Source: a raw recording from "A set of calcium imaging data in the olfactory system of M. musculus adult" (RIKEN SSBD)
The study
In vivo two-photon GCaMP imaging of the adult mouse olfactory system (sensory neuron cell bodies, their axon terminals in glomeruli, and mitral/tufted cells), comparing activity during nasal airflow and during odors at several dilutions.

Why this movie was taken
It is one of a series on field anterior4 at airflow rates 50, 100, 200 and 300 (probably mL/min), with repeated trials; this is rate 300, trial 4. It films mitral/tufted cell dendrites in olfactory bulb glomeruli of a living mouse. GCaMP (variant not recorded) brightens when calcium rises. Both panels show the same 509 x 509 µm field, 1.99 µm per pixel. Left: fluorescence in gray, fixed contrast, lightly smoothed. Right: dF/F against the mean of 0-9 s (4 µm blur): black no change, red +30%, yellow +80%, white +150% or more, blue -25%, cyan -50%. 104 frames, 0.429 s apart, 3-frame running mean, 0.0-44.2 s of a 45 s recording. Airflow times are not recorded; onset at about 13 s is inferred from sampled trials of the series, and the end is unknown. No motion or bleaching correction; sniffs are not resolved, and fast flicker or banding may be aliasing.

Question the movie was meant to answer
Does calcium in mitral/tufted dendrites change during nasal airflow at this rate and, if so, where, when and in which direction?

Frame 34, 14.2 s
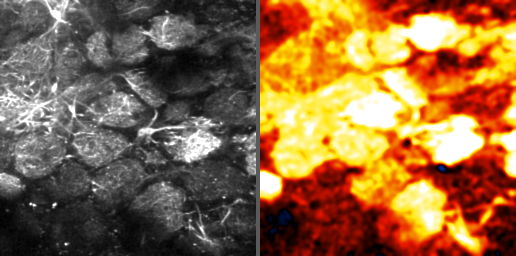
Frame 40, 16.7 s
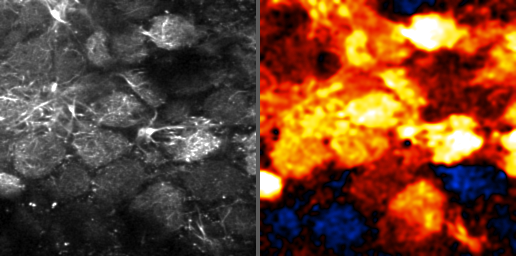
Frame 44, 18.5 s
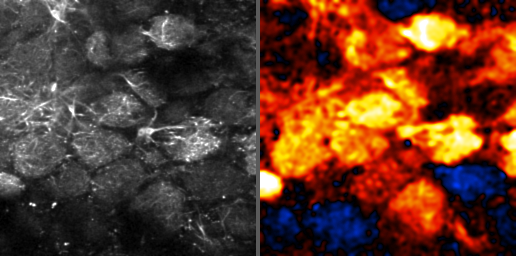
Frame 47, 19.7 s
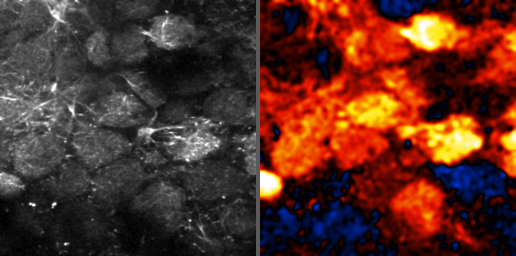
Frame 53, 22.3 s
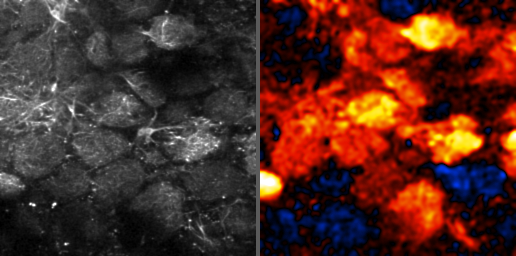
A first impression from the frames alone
Depth of suppression does not predict the late excitation, which argues against simple post-inhibitory rebound. Frames: the glomerulus beside the brightest tuft falls deepest (about -16%) but later reaches only about +9%, near 32 s. The dim pair falls only 5-10%, begins to recover before or at offset, and then climbs to about +25% and stays raised for more than 10 s. The round glomerulus and the dark-zone patch show no clear early overshoot. The notes report that the dim pair's rise repeats after offset in other trials. Inference: the pair probably receives its own delayed excitatory or OFF input, or slow sensory input such as air or odour clearing from its receptor zone, rather than rebound scaled to inhibition. Dim baselines could distort dF/F, so relative amplitudes are uncertain.

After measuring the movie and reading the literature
Suppressed glomeruli come back differently after airflow stops
After strong air stops flowing through a mouse's nose, two of four quieted smell-processing units became brighter than before for several seconds, and in two of five recordings a third unit that had been quieted about as much did not.

The decisive test for the title came out mostly against it. Across four suppressed glomeruli, those held lower on average during airflow also tended to end higher (raw rank correlation 0.8-1.0 in five of five strong-airflow trials). Four glomeruli cannot settle this, and other depth measures disagree (maximum depth -0.4 to 1.0; absolute counts -0.8 to 0.2), but 'depth does not predict the late excitation' cannot be kept as a general statement. The tests of mechanism, sensory-terminal imaging and varied airflow duration, could not be run.

What remains is narrower. When strong air stops, two small dim neighbours rise 24-50% above their starting level at 28-34 s in five of five trials, while the glomerulus beside the brightest tuft stays between -10 and +11%. The late-to-minimum ratio, which an additive black level cannot change, is higher in both of the pair in all five trials, and survives moved ROIs, retained gamma and background subtraction. In two of the five (300_4, 300_1) the third glomerulus was suppressed about as much, yet did not rise above baseline. Those two trials are the real evidence against a rebound with one gain for all. In the other three it was simply suppressed less on average.

The first reading needs correction. The 'shallow' pair came from the dF/F panel, where detector offset dilutes dim regions. The pair's steep rise begins at about offset, with a small creep before, and only its peak is late. The dark-zone patch falls mainly after offset, so it is not a suppressed example.

More evidence cuts both ways. Blocks inside the pair region show deeper suppression with larger rise in five of five trials, though edge dilution could cause that; outside it there is no consistent relation. In the one weak-airflow trial one of the pair is held down as deeply, long after the tuft has decayed, and rises only briefly; the other does not rise. That trial drifts. The comparison glomerulus is spontaneously active and had fallen by a third before airflow in that trial.

So unequal post-offset gain is seen; its cause is untested. Rebound or disinhibition of differing strength fits at least as well as a separate OFF input. The record has no paper, and the likely source, Iwata et al. 2017, was not found in the open collection. The nearest opened work shows odour-inhibited juxtaglomerular neurons rebounding in 4 of 7 cells, with variable size, beside true OFF cells (PMC3578271). New here is only the airflow setting and the M/T dendrites, in four glomeruli of one field.

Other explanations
1. Rebound or disinhibition with glomerulus-specific or threshold-like gain. For: onset at offset, rank correlation with depth, variable rebound known in bulb neurons (PMC3578271). Against: peaks 5-8 s after offset and outlasts 10 s, long for membrane rebound (established knowledge). About 45%.
2. Sensory origin (suppressed then released or enhanced receptor-neuron drive). For: M/T suppression usually mirrors glutamate input (PMC8059884); B1 suppression outlasts the tuft's excitation in 50_4 (one trial). Against: no direct evidence here. About 35%.
3. Baseline state. A is spontaneously active (it fell about 35% before airflow in 50_4), so its late level follows state; a shared-baseline shift could also explain why, in the four 300 trials, deeper pair suppression goes with a smaller late rise. About 15%.
4. Offset, scattered light, box ROIs. Explains the false 'shallow' pair and leaves depths uncertain (background subtraction doubles A's depth); does not explain the late rise or the ratio order. Less than 5% for the contrast.
5. Movement or focus: <3%.

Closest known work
Nearest, opened by keyword: PMC3578271, in vivo mouse juxtaglomerular neurons. Odour-inhibited cells resume firing at offset, 4 of 7 rebound, size varies between cells and even between responses of one cell; separate OFF cells follow offset. Same: variable post-offset excitation after inhibition. Left as new here: airflow stimulus, M/T dendrites, and repetition in the same glomeruli of one field.
PMC8059884 (opened by keyword): M/T suppression nearly always accompanied by suppressed glutamate input; odour, no OFF analysis in passages read.
PMC6397952 (opened by keyword): OFF-like M/T responses to concentration decrements; odour, spikes.
PMC11908152 (opened by keyword): M/T glomerular suppression grows with excitation of others; no post-offset analysis in passages read.
PMC8127944 (opened by keyword): notes inhibition-induced rebound in tufted cells, citing Cavarretta 2018.
PMC3027679 (opened by keyword): deodorised airflow alters mitral firing; no offset response in passages read.
PMC12506969 (opened by keyword): airflow discrimination and bulbar inhibition.
PMC4219419 and PMC5719977: keyword look-up returned no match. PMC6596515 (Wu 2017, airflow in the bulb): not available.

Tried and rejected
'Depth does not predict the late rise' as a general claim: the rank test came out against it. dF/F-panel percentages: offset compresses dim regions. Block correlation as a many-glomerulus test: blocks belong to a handful of glomeruli. 50_4 as a clean control: baseline and field drift about 10%. Excerpting and processing: 3-frame averaging, gamma and ROI placement do not create the ratio contrast (jitter 200/200 per trial, gamma-kept ratios, non-overlapping frames). Positive controls: the same traces show tuft excitation (+147%) and the dark-patch dip. Not runnable: sensory-terminal imaging, airflow-duration series, more fields or animals.

